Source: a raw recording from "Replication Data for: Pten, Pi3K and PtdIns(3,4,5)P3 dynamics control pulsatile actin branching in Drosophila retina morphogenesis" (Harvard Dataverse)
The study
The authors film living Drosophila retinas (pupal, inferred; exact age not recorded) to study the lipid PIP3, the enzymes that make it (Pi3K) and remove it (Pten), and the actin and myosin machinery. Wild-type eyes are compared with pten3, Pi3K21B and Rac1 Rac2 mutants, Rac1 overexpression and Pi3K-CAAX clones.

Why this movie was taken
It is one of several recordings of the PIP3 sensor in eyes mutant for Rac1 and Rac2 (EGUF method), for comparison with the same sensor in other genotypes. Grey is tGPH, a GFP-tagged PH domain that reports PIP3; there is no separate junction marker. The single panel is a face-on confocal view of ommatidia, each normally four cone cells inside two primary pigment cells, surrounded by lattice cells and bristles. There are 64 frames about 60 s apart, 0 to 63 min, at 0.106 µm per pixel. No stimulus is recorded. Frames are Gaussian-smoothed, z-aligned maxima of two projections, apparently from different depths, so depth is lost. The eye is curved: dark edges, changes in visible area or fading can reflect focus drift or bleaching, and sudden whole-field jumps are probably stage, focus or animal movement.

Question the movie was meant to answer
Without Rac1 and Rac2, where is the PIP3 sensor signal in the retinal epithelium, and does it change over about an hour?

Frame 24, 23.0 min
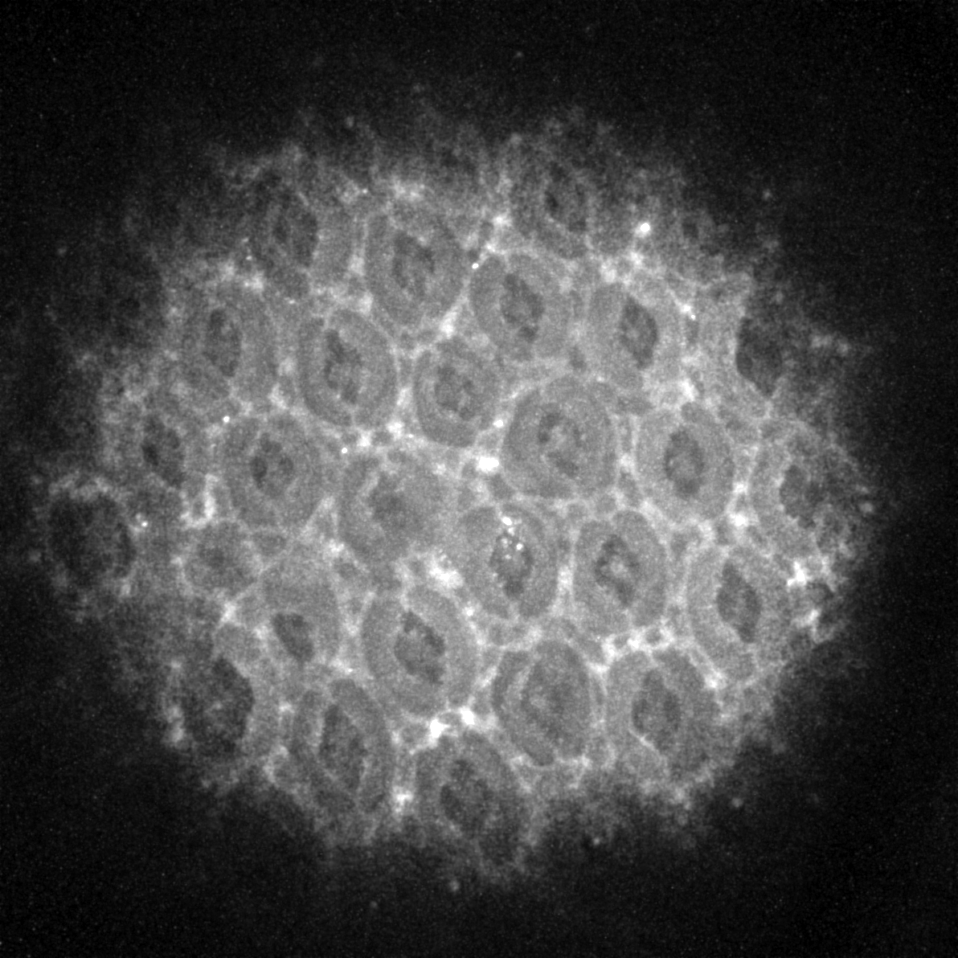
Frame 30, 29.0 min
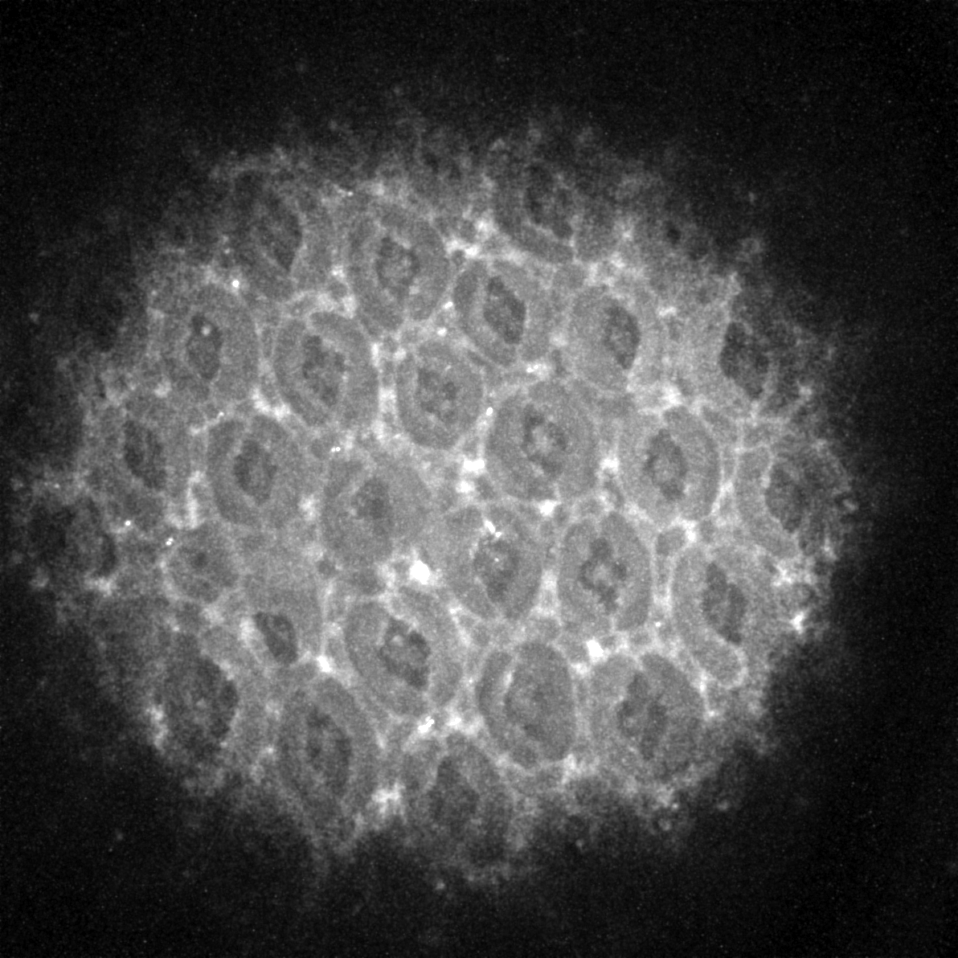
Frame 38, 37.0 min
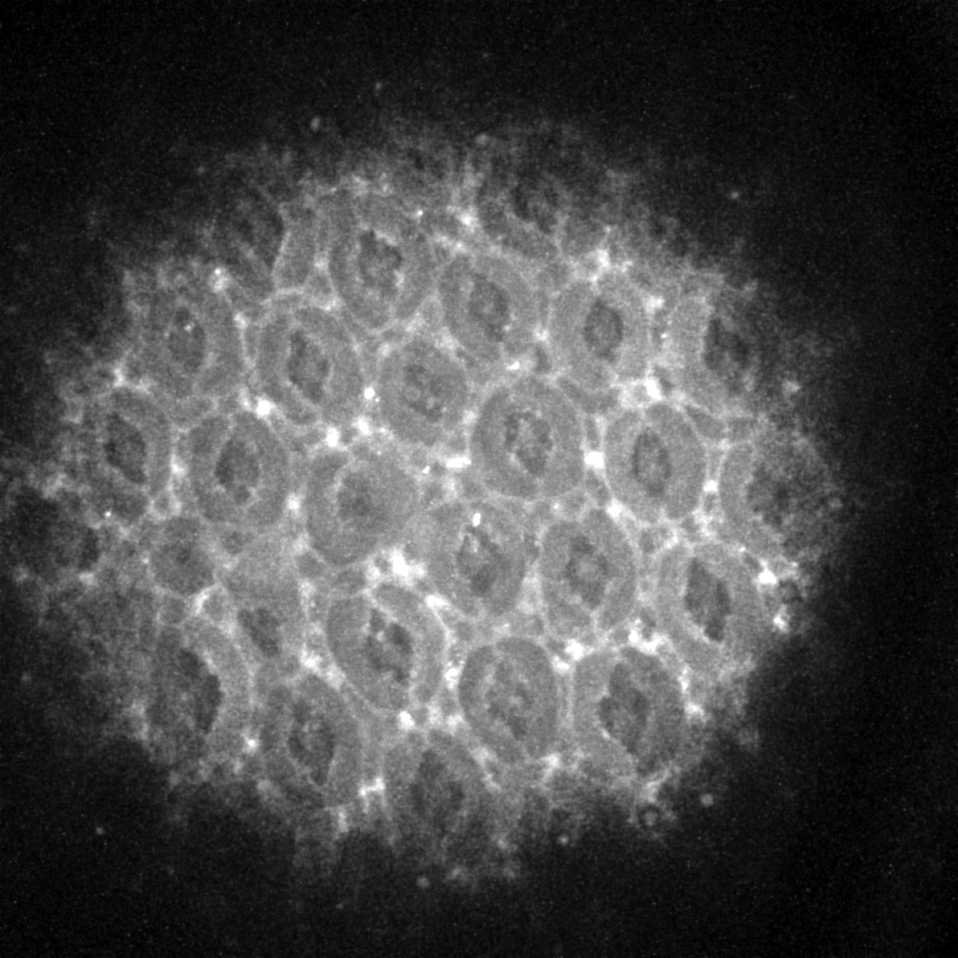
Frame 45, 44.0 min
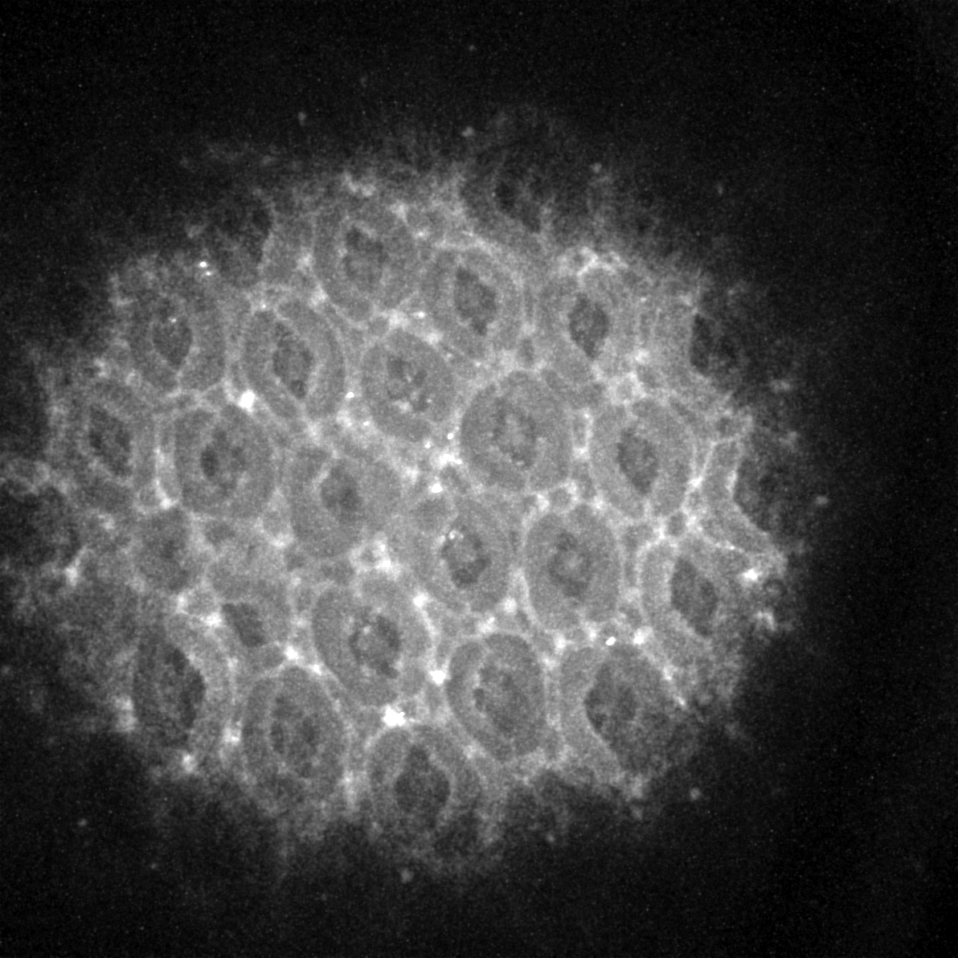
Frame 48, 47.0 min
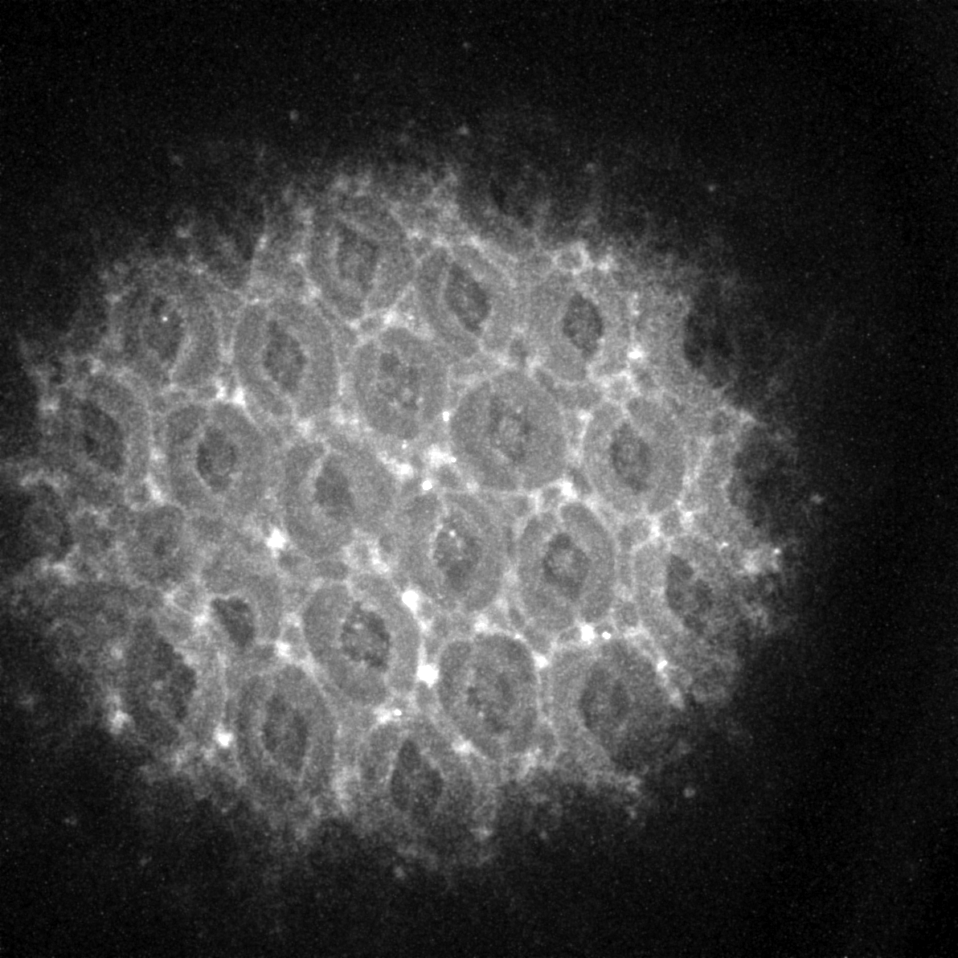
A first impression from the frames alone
The same lattice corner switches between a compact bright patch and a ring around a small dim cell. Seen: the right-hand corner is compact at 23 min, a hollow outline at 25 and 30 min, compact again near 39 and 56-57 min, and a clear ring at 61 min. The corner above is compact at 34-36 min and a ring at 46-50 min. Inference: a small lattice or bristle-group cell may repeatedly close and reopen its apical surface, piling up membrane and sensor when closed. Part of the apparent PIP3 pulsing would then be a readout of cell area. Focus or tilt could contribute.

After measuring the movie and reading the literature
Bright patches flicker beside cells that stay open
At two corners of one fly retina lacking Rac1 and Rac2, bright spots of the PIP3 sensor brighten and fade beside three small dim outlines that remain visible, so the apparent switch between patch and ring is not seen to be one cell closing and reopening.

Small cells of the retinal lattice meet at corners where the PIP3 sensor is often brightest. The first reader saw two corners of a Rac1 Rac2 mutant eye alternate between a compact bright patch and a ring round a dim centre, and proposed that a small cell closes and reopens its apex. The decisive checks, a junction marker and separate z-planes in this genotype, are not available, so true apical area is untested.

After drift correction, including the stage jump at frames 48-49, the described images are present at the described times. Followed minute by minute, they are not one structure. The right-hand corner holds an upper dim profile, a lower-left dim profile and, beside both, a bright patch. The early hollow outline is the upper profile; the ring at 61 min is the lower-left one. In the corner above, the ring is also visible while its neighbouring patch is bright.

All three dim centres stay below their patch in 64 of 64 frames. Along lines from centre to patch, the patch spot never becomes the dim interior of a ring (0 of 64 frames). A faded patch can approach the dim level, and automated area tracking was unreliable.

In three Rac1 Rac2 movies, 17 of 460 small dim profiles filled to 0.9 of rim brightness in at least two frames, while a pasted real patch was detected 25 of 25 times in each movie. On viewing, none of the 17 is a clear reversible closure; outlines drift across the fixed spot, or the margin is too noisy to judge. Choosing profiles that are dark on average favours persistent ones.

The annulus round a patch does not dim as the patch brightens (rho +0.42; +0.15, not significant), so local redistribution finds no support. In two wild-type movies, E-cadherin-outlined area goes weakly with brighter rim tGPH (35 and 29 cells). That segmentation is coarse and the genotype differs.

Best reading for these two corners: tGPH accumulates and fades at shared contacts, and the outlines of persistent neighbours show when it fades. The cause of the flicker is untested. Projection matters: the movie is a maximum over two depths, patch brightness is inversely related to field sharpness (rho -0.42, -0.25), and the corners share some variation, so focus contributes and could be more. PIP3 and folded membrane cannot be separated without a neutral marker. PIP3 dynamics in this tissue are the source study's stated subject; the paper was not available. The only paper opened, PMC11001887, concerns another tissue. The closing-and-reopening finding should not be carried forward.

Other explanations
1) First reader's reading: one small cell closes and reopens, piling up membrane and sensor. For: ring and patch images do alternate at a corner; an unresolved cell under the patch is possible. Against: 3 of 3 profiles persist, 0 of 64 frames with a ring interior at a patch spot. About 0.07.
2) Focus, tilt or projection as main cause. For: patch brightness falls as whole-field sharpness rises (rho -0.42, -0.25), the sites share some variation (rho 0.32), and the right margin dims late. A maximum of two depths can bring a deeper or shallower signal over a corner. Against: no relation to field mean (-0.06, 0.19). Cannot be excluded without z-planes; about 0.15.
3) Small displacement of neighbours. The dark profile beside the patch at site 1 shifts at frames 61-64, and probably adds to the last ring. Compatible with the best explanation.
4) Repeated frames, uncorrected stage jump or saturation: not the cause.

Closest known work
PMC11001887, the only paper opened, in excerpts: Rac1/Rho1, basal actomyosin pulses, ruffles and area growth in Drosophila follicle cells. Same: local membrane activity compared with cell area. Differs: basal surface, another tissue, Rac present, no PIP3 sensor in the passages read.
Source paper (no PMC id found, not opened): by its title, PIP3 dynamics and pulsatile actin in the same tissue.
PMC3174941 (abstract only): amnioserosa apical pulsations; embryo, no PIP3 mentioned.
PMC9264614 (abstract only): PIP3 accumulates in circular dorsal ruffles; cultured tumour cells, growth factor.
Left as new: nothing established. The proposed closing and reopening is not supported, and flickering tGPH is the source study's own subject.

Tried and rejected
Watershed area tracking: two-fold frame-to-frame jumps from over-splitting; target missed in 14 frames for A, 2 for B, 1 for C. Area-brightness correlations (B -0.19, A +0.24, n.s.) not used; area-total rho about 0.9 is trivial.
Dark-to-bright distance (1.52-2.55 um at site 1, 1.14-3.04 um at site 2): partly imposed by the search windows, so replaced by line profiles.
Selection-free search for peaks becoming ring centres: no output, then failed its painted control; discarded.
'Darkest point in core' survey: failed its painted control; replaced by the disc mean, 25 of 25 controls per movie.
Peak against window mean (detrended rho 0.78, 0.67): includes the patch itself; the annulus is used instead.
A check stopped with a script error and was rerun as a check.

